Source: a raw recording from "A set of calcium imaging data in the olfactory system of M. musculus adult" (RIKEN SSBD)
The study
In vivo two-photon GCaMP imaging of sensory neuron cell bodies, their axon terminals in glomeruli, and mitral/tufted cells, comparing activity during nasal airflow (natural breathing, artificial sniffing or continuous flow) and during odors at several dilutions.

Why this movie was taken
It is one recording of many in that comparison, not chosen for what it shows, and may be uneventful. A living, tracheotomized mouse receives octylamine 1:100 (read from the file label) for 12 s, with artificial sniffing, one cycle per 0.6 s (inferred). GCaMP3 reports calcium in mitral/tufted cells, inferred to be dendrites in glomeruli; the mouse line is not given. Both panels show the same 362 x 24 µm strip, 0.66 µm per pixel. Top: gray fluorescence, lightly smoothed. Bottom: dF/F against the mean of 48-53 s, 4 µm blur: black no change, red +30%, yellow +80%, white +150% or more, blue -25%, cyan -50%. There are 289 frames 0.097 s apart, each the mean of 3 scans, covering 48.0-75.8 s of 81 s. Stimulus times were not recorded; onset near 55 s is inferred from sampled trials, so offset would be near 67 s. Motion and bleaching are uncorrected and detector offset is not subtracted, so tissue shifts can mimic changes.

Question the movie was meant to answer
Does fluorescence in this strip change around the odor period or with the sniff cycle, and if so where, when and in which direction?

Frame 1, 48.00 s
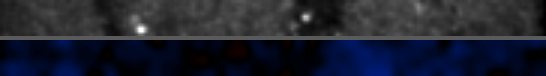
Mitral and tufted cells, the output neurons of the olfactory bulb, send apical dendritic tufts into glomeruli, where sensory axons sharing one odorant receptor release glutamate onto them. Juxtaglomerular interneurons shape that input, so odor can either excite or suppress a tuft. Calcium enters dendrites during synaptic drive and spikes, and GCaMP3 reports it with a lag of tenths of a second. Airflow alone can also drive the system, since some sensory neurons respond to mechanical stimulation or residual odor; each 0.6 s artificial sniff could therefore leave a calcium ripple even in clean air. Octylamine will test whether particular glomeruli depart from that rhythm.

Here, about 7 s before the inferred onset, the tufts are at rest or within the sniff cycle. Dim, finely textured neuropil forms broad territories, probably glomeruli, parted by two darker gaps that may be vessels or periglomerular borders. The compact bright spots beside or within the gaps could be small labelled processes or autofluorescent deposits. Neuropil just beyond the second gap lies modestly below its 48-53 s mean, while the middle territory is near it. That could be a low point between sniff-driven calcium rises in one glomerulus, but one frame cannot separate this from noise or tissue movement.

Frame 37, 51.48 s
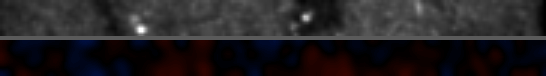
The mitral and tufted dendrites beyond the second gap are already following the airflow: their calcium rises and falls with nearly every artificial sniff, about 3.5 s and more before the inferred odor onset. Six small peaks, at 48.39, 48.97, 49.54, 50.12, 50.80 and 51.38 s, come about 0.6 s apart. The cycle averages about 5% either side of the mean, reaching 14% at 48.97 s and falling to about -7% between peaks, so 50.32 s is simply a trough. There is no sustained change on top of it.

This supports my earlier idea of a low point between sniff-driven rises. Sensory axons responding to nasal pressure, or to traces of odor in the air, would both produce it, and the movie cannot separate them. In other mouse bulbs GCaMP3 also carries a signal at the breathing rate before odor (PMC4429559). The other territories show hardly any such cycle, 1-2% at most. That restriction to one glomerulus argues for synaptic input to receptor-matched tufts and against breathing or pulse moving the whole tissue; the compact spots are steady at this rate.

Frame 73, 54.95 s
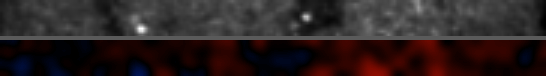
The mitral and tufted tufts beyond the second gap are still cycling with the sniff and have not yet begun an odor response. Small calcium peaks return near 51.96, 52.54, 53.12, 53.79 and 54.37 s, with troughs of about -5 to -7% between most of them. The weak rise at 54.95 s is the next one: it reaches only about 7%, less than the 14% peak at 48.97 s, and arrives on schedule. A steady train of input, one pulse per sniff, explains it without odor.

The first territory shows a separate small swing, to about 8% at 53.60 s and 5% near 54.2 s, before returning to baseline; it is brief and could be spontaneous input. The middle and far territories remain within about 5% of baseline. Because the cycle stays confined to one stretch of neuropil while the compact spots hold still, it probably reflects local synaptic drive and not a shared movement.

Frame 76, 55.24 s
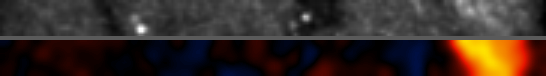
The mitral and tufted dendrites of what is probably a single glomerulus have switched on abruptly at the far end of the strip. Their calcium signal is near baseline at 55.05 s, averages about 12% by 55.14 s and about 65% by 55.24 s. The active neuropil spans up to about 50 µm, plausible for a slice through a mouse glomerulus, and brightens in streaks that may be dendritic branches. Such a fast, shared rise suggests synchronous glutamate input from sensory axons, probably amplified by dendritic excitation and spiking.

The sharp oblique edge shows that the territory beyond the second gap holds at least two functional units, since the sniff-locked cycle belongs to the nearer one. That one passes an ordinary peak at 55.05 s and is now falling through baseline, as it does in every cycle, so its faint negative patches cannot yet be called inhibition.

Steady compact spots make movement unlikely. The timing fits octylamine arriving, but one event cannot yet exclude a spontaneous or airflow-driven burst.

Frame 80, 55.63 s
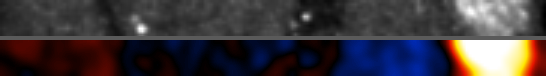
The mitral and tufted tufts of the active glomerulus keep gaining calcium, then crest, while those of the neighbouring glomerulus lose calcium. In the active one, dF/F passes 100% by 55.34 s and reaches 150% or more over much of the neuropil by 55.43 s. The raw brightness crests at 55.53 s, so the climb has ended and is not merely hidden by the saturated dF/F scale. Its borders barely move, as expected if receptor-matched axons drive one glomerulus without exciting its neighbour.

Next door, the ordinary fall after the sniff peak at 55.05 s does not turn round. The signal reaches about -7% at 55.43 s, the usual trough, and goes on down to about -12% by 55.63 s, when the next sniff peak was due. This missing peak is better evidence for suppression than the depth alone. Juxtaglomerular interneurons driven by the strong glomerulus could be responsible, or octylamine could be reducing this glomerulus's own sensory input. Because a normal fall was already under way, the delay behind the excitation cannot be timed precisely. The weak positive signal in the first territory, about 5%, is still within earlier fluctuations.

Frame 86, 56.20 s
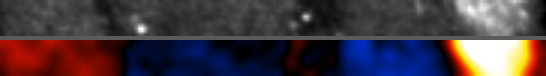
The strongly driven glomerulus takes a second pulse of calcium, probably from a second sniff. Its signal sags from its crest at 55.53 s to about 120% at 55.82 s, then climbs back to 150% or more over most of the neuropil by 56.01-56.11 s. The crests are about 0.55 s apart, as expected if axonal glutamate release renews at each inhalation, with GCaMP3's decay partly bridging the gap.

The first territory's tufts now gain calcium in steps, from about 5% at 55.63 s to 10% at 55.82 s, level until 56.01 s, then up to about 17% across most of their neuropil by 56.20 s. My earlier reading of ordinary fluctuation now looks too cautious: this is probably a slower, weaker excitation, perhaps from sensory axons less sensitive to octylamine.

The glomerulus next to the strong responder stays about 13-15% below baseline, lower than any of its earlier troughs, and its sniff cycle has almost vanished. Losing the rhythm as well as the level fits sustained suppression of sniff-driven input better than a passing swing. The middle territory is faintly negative, by 2-5%, too weakly to call inhibition alone. Stable compact spots argue against sideways movement.

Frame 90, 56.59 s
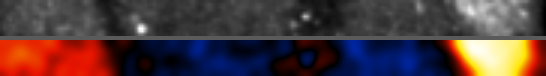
The first territory's mitral and tufted tufts are now clearly excited, while the strongly driven glomerulus is losing calcium. Calcium in the first territory climbs from about 17% to 33% above baseline by 56.40 s, then levels off until 56.59 s. This is another step followed by a plateau, about 0.6 s after the last, so each sniff seems to add calcium. The rise covers most of its neuropil and stops near the first dark gap. Weaker axonal drive that has to sum over several sniffs could explain the delay, as could early inhibition that slowly lifts.

The strong glomerulus falls from about 150% to 117-119% at 56.40-56.49 s, then makes a small third crest of about 125% at 56.59 s. Crests at 55.53, 56.1 and 56.59 s, about one sniff apart, support sniff-locked input, while their final decline suggests adaptation or feedback inhibition.

Its neighbour remains about 10-14% below baseline without its usual cycle, and the middle territory stays faintly negative. Opposite changes at the two ends, with compact spots in place, argue against a uniform focus shift.

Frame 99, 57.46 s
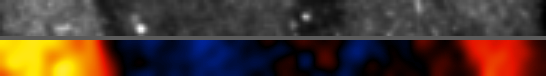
The strong responder's mitral and tufted tufts are losing their drive while the first territory's tufts take over as the most active. In the strong glomerulus calcium falls without rebound, from about 125% above baseline at 56.59 s to 65% at 57.07 s and 33% at 57.46 s. It halves in roughly 0.4 s. GCaMP3 can halve in about 0.2 s after brief spike trains in cortical slices (PMC3465963), so calcium entry is collapsing but need not have stopped at once. With odor presumably still flowing, sensory adaptation, presynaptic inhibition of axon terminals or depolarization block could explain this. No fourth crest appears when the next sniff is due, so the three-sniff response has been shut off and not merely paused between inhalations.

The first territory climbs from about 33% to 67% by 57.07 s, holds near 65% until 57.27 s, then reaches 74%. This continues its stepwise rise, and a bright streak, perhaps a dendritic branch, stands out.

The strong responder's neighbour returns toward baseline as that glomerulus fades, which fits inhibition relayed from it, though timing alone cannot prove it. The middle territory stays faintly negative.

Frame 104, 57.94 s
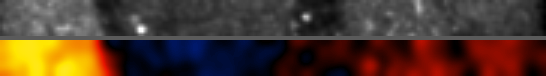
The mitral and tufted tufts next to the strong responder come out of suppression and move above baseline. Their neuropil is still mixed, within a few percent of baseline, until 57.75 s; a weak rise then spreads across most of it, reaching about 11% by 57.94 s, with a few fine processes, perhaps dendrites, standing out in the raw signal. Release from juxtaglomerular inhibition, with rebound or ongoing axonal input, could explain it. This territory carried sniff-driven input before odor, so the return of that input is the simplest reading.

The strong glomerulus continues down, more slowly, from about 33% to 17%, still without a rebound. The opposite directions of these adjoining territories argue against a shared focus shift.

The first territory's tufts reach about 81% at 57.56 s, then ease to about 74% by 57.94 s. This pause between sniffs resembles the earlier plateaus, so a small sniff-timed component probably rides on its sustained drive. The middle territory stays about 5% negative.

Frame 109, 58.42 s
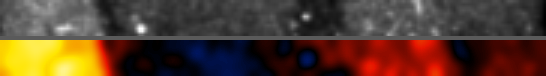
The mitral and tufted tufts next to the former strong responder move from release into a definite calcium rise. After a small dip near 58.14 s, their signal climbs over about 0.3 s from roughly 7% to 21% above baseline. Most of the neuropil brightens together, up to the oblique border, with fine dendrite-like processes standing out. The rise already exceeds every pre-odor sniff peak in this territory, the largest of which was 14%, so it is more than a return to the resting cycle. Renewed excitation, by rebound from inhibition or by sensory input no longer masked, fits; persistence would favour odor drive.

Across that border, the strong glomerulus slips to about 9%, still without re-excitation. The first territory steps from about 74% to 87-88% by 58.23 s and holds there, about one sniff after its previous step, so its drive is sustained and still pulsed. The middle territory stays weakly negative but is patchier, with its margins near baseline. A compact spot in the second gap dims modestly, so a slight focus shift could colour the weakest changes, but not these opposite trends.

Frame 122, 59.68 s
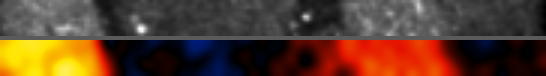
The mitral and tufted tufts next to the former strong responder are now in sustained excitation, delivered in sniff-timed pulses. Their calcium peaks at about 26% at 58.62 s, sags to 18% at 58.91 s, peaks again at about 33% at 59.20-59.29 s and is rising once more, at 36%, by 59.68 s. The peaks are about 0.6 s apart, matching the cycle this glomerulus showed before odor, but each stands on a higher floor. The rise fills the neuropil between the second gap and the oblique border and has outlasted any earlier swing. Sensory input no longer masked by inhibition fits better than a brief rebound, though slow recruitment would look similar.

The strong glomerulus settles to baseline, so its tufts stay silent while odor is presumably still flowing. The first territory peaks near 89% at 58.71-58.81 s, then dips to 75% at 59.10 s and returns to 81% at 59.29 s, so it too carries a sniff-rate ripple as it passes its maximum. The middle territory drifts back toward baseline, which weakens any case for inhibition there.

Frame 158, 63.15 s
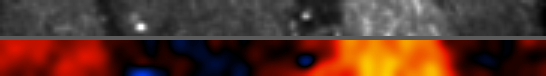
The mitral and tufted tufts of the first territory gradually lose their calcium while those next to the former strong responder keep gaining it, so the lead passes between glomeruli with odor presumably still flowing. The first territory falls from about 77% above baseline to 54% by 60.84 s and about 21% by 63.15 s. Taking nearly 2 s to halve, it fades much more slowly than GCaMP3 decays, so drive is probably tapering rather than stopping, through receptor adaptation or growing inhibition.

The other glomerulus climbs from about 36% to 57%, one sniff at a time: peaks near 59.87, 60.45, 61.13, 61.71 and 62.29 s grow from 42% to 61%, with dendrite-like processes brightening inside a steady border. A rise lasting nearly five seconds makes simple post-inhibitory rebound unlikely; repeated sensory input that sums or is progressively unmasked fits better.

The former strong responder stays near baseline, and the middle territory is patchy. The tissue slides by about 1 µm during this interval, which explains the negative patch beside the brightest compact spot, and the spot in the second gap dims by about a tenth. A slide this small cannot produce such large opposite trends.

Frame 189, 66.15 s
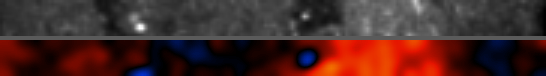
The mitral and tufted tufts next to the former strong responder pass their highest level but remain rhythmically driven. Their calcium peaks at about 65% at 63.44 and 64.02 s, then at about 55% at 64.60, 65.28 and 65.86 s, with troughs deepening from 48% to about 33%. The low value at 66.15 s is mostly one of these troughs. The average therefore eases from about 57% to 43% while the sniff-locked swing grows. Such pulses every 0.6 s point to fresh sensory input at each sniff. Receptor adaptation or growing inhibition may be removing a sustained component, so that the pulses stand out more clearly.

The first territory pauses near 22-25% until about 64.12 s, then fades to about 8%, with a 2% ripple at the same rate, consistent with tapering input. The former strong responder remains near baseline, with a weak negative patch too small to call suppression.

A thin curved process in the second gap stays about 40-50% above baseline, perhaps an active dendrite belonging to the excited glomerulus, but low baseline fluorescence or tissue drift could exaggerate it.

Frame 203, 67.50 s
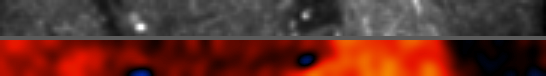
The mitral and tufted tufts of the middle and first territories gain calcium together just after the inferred end of the odor, which looks like an offset response. The middle territory, close to baseline throughout the odor period, rises from about 2% at 66.92 s to 9% at 67.31 s and 11% by 67.50 s across most of its neuropil. The first territory reverses its decline, from about 10% at 67.21 s to 21% by 67.50 s. Both changes are weak but broad. The same paired rise occurs in three repeat trials, with the middle territory rising 12.1-12.2 s after the strong glomerulus fires in every one, which matches a 12 s exposure. Release from odor-driven inhibition, or renewed airflow input once octylamine leaves the receptors, could cause it. Responses to odor offset are known but rare among mouse glomeruli (PMC3578271).

The strong responder's neighbour continues its sniff-locked pulses, with peaks at about 44% at 66.5 s and 52% at 67.02 s and troughs near 30%. The jump at 67.02 s is one of this train, so it owes nothing to the offset. The former strong responder stays near baseline, arguing against a uniform brightening, and the slow tissue slide had already levelled off.

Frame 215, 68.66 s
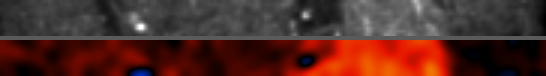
The mitral and tufted tufts next to the former strong responder go on receiving one pulse of input per sniff, apparently unbroken by the end of the odor. Their calcium rises from about 40% above baseline to 53% at 67.69 s, eases to about 41% at 67.88 s, climbs to about 56% at 68.17-68.27 s, then falls to about 35% by 68.56 s. These peaks continue the 0.6 s train, so the final drop is an ordinary trough. GCaMP3's decay smooths each pulse without hiding it.

The pulses outlast the inferred offset by over a second. Because this glomerulus also followed the sniff before odor, airflow is a likely carrier; lingering octylamine or raised sensitivity after odor could explain why the level is now so much higher.

The first territory's offset rise is brief: its calcium peaks at about 24% at 67.60 s and fades to 8%, over roughly a second. The middle territory peaks near 12% at 67.9 s and keeps about 7%, so its change is more lasting. The former strong responder remains near baseline. Such different time courses argue against a shared movement.

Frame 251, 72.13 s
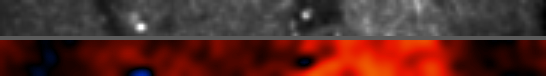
The mitral and tufted tufts next to the former strong responder remain active about 5 s past the inferred offset, still pulsing with the sniff. Six more peaks follow about 0.6 s apart, between about 40% and 59% above baseline, with troughs near 28-35%, all within an unchanged border. The average stays near 42%. Since GCaMP3 falls markedly between sniffs, the tufts must be driven afresh each time. The pre-odor cycle in this glomerulus swung only about 5% either side of baseline, whereas it now swings about 10% on a raised floor, so airflow input alone, unchanged, is not enough. Lingering octylamine, airflow input made stronger by odor, or persistent circuit activity could supply the rest.

The first territory's tufts are back within 2-5% of baseline, with small, shifting negative patches too weak to call suppression. The middle territory stays raised by about 7-10%, with a faint ripple at the sniff rate. This persistent weak excitation began at the offset, though slow focus drift could contribute. The former strong responder remains near baseline, with no visible response to odor ending.

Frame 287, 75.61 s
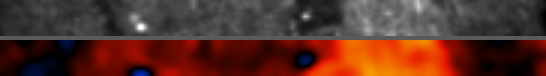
The mitral and tufted tufts next to the former strong responder hold a steady, sniff-paced activity about 8 s past the inferred offset. Their calcium peaks at about 59% at 72.52 s and 56% at 73.10 s, then near 50% at each later sniff, and returns to about 30% between peaks. The average stays near 40-42%, so calcium entry and removal balance over each cycle and the glomerulus is neither gaining nor clearly fading. The pulses remain regular at 0.6 s, which points to input carried by the airflow, with lingering octylamine or a lasting change in the circuit explaining the raised level.

The first territory stays near baseline; its weak negative patch near the first gap is only about 1%, within noise or drift. The middle territory creeps from about 10% to 12-14%, and its faint ripple runs roughly half a cycle out of step with the strong responder's neighbour. Different delays of sniff-driven input among glomeruli could cause that. The former strong responder remains near baseline. The recording therefore nears its end with one glomerulus strongly paced by the sniff and another weakly raised since the odor ended.

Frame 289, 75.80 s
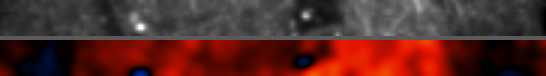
The mitral and tufted tufts of the most active glomerulus drop into another trough between sniffs as the recording ends. Their signal falls from about 47% above baseline to 29% within 0.2 s, across most of the neuropil and inside the same border. Earlier troughs in this train bottomed out at the same 28-33%, so calcium entry has probably only paused until the next sniff-driven burst of axonal input.

The middle territory rises slightly, to about 14-16%, as its own faint cycle runs out of step, and the other territories stay flat, which argues against a shared movement. Overall, the odor period brought a fast transient in one glomerulus, a slower one in the first territory, and brief suppression then prolonged excitation in the strong responder's neighbour. The end of the odor probably brought a brief rise in the first territory and a lasting one in the middle. Sniff-locking is strong in the neighbour both before and after odor, absent while it is suppressed, and visible as steps or crests elsewhere. The prolonged activity is carried by the sniff, but its raised level cannot be assigned to odor, airflow or the circuit without recorded stimulus times.

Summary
Sensory axons sharing one odorant receptor excite mitral and tufted dendrites within a glomerulus, while juxtaglomerular interneurons can suppress them. GCaMP3 reports the resulting dendritic calcium with a lag. Before about 55 s, the tufts next to the far glomerulus already followed the artificial sniff, with calcium cycling about 5% either side of baseline every 0.6 s. At 55.14-55.43 s, tufts in the far glomerulus gained calcium to 150% or more above baseline in pulses over about three sniffs, then lost most of it by 57.5 s and stayed near baseline. Its neighbour dipped about 12-15% and lost its sniff cycle from about 55.5 s, recovered as the strong response faded, and rose above baseline by 57.94 s. The first territory responded more slowly and in steps, reaching about 89% near 58.8 s and fading to about 10% by 67 s. The neighbour's sniff pulses peaked at about 65% near 64 s and continued between about 30% and 50-60% to the end. Near 67.3 s the first territory rose briefly to 24% and the middle territory rose to about 10% and stayed raised, probably an odor-offset response. One odor, then, recruited glomeruli with different onset, adaptation, inhibition and coupling to the sniff.

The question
Yes, for both. Around the inferred odor period there is a fast rise in the far glomerulus (from 55.14 s), a stepwise slow rise in the first territory (55.63-58.8 s), and a decrease then a prolonged rise in the far glomerulus's neighbour (about 55.5 s, then 57.94 s onward). The decrease is small, but it goes below earlier troughs, skips the sniff peaks that were due, and recurs in three repeat trials at about 8-17%. A probable offset response appears in the first and middle territories near 67.3 s; in all four trials the middle territory's rise comes 12.1-12.2 s after the strong glomerulus fires, matching the 12 s exposure. Sniff-locking at 0.6 s is clear in the neighbour: about 5% before odor, nearly absent during suppression, and 6-11% from 60 s to the end. It appears as three crests in the strong glomerulus and as steps in the first territory. Movement at the sniff rate is too small to explain it. Stimulus and sniff times were not recorded, so the link to odor and inhalation phase rests on timing, repetition and period.

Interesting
1. The neighbour lost both its calcium level and its sniff rhythm just after the strong glomerulus switched on, and recovered as it faded. Interglomerular inhibition, or reduced sensory input to this glomerulus, could do this. The suppression is fairly secure because it recurs in all four trials; the mechanism is not. Blocking GABA receptors locally, or stimulating the strong glomerulus alone with light, would test it.

2. The strong glomerulus fell silent within about 2.5 s, after about three sniffs, in all four trials, while odor presumably continued. Receptor adaptation, presynaptic inhibition or depolarization block could explain this. In earlier work, habituation of glomerular responses reflected reduced input from the sensory periphery (PMC4585128), though after much longer exposure. Imaging calcium or glutamate release in its sensory axons would separate lost input from postsynaptic silencing.

3. The neighbour was paced by the sniff before odor and, more strongly, for 8 s after its inferred end. Nasal airflow sensed by the sensory neurons, residual odor, or a lasting circuit change are candidates. The rhythm and duration are secure; the cause is not. Pausing the airflow, changing sniff rate, and recording odor concentration would distinguish them.

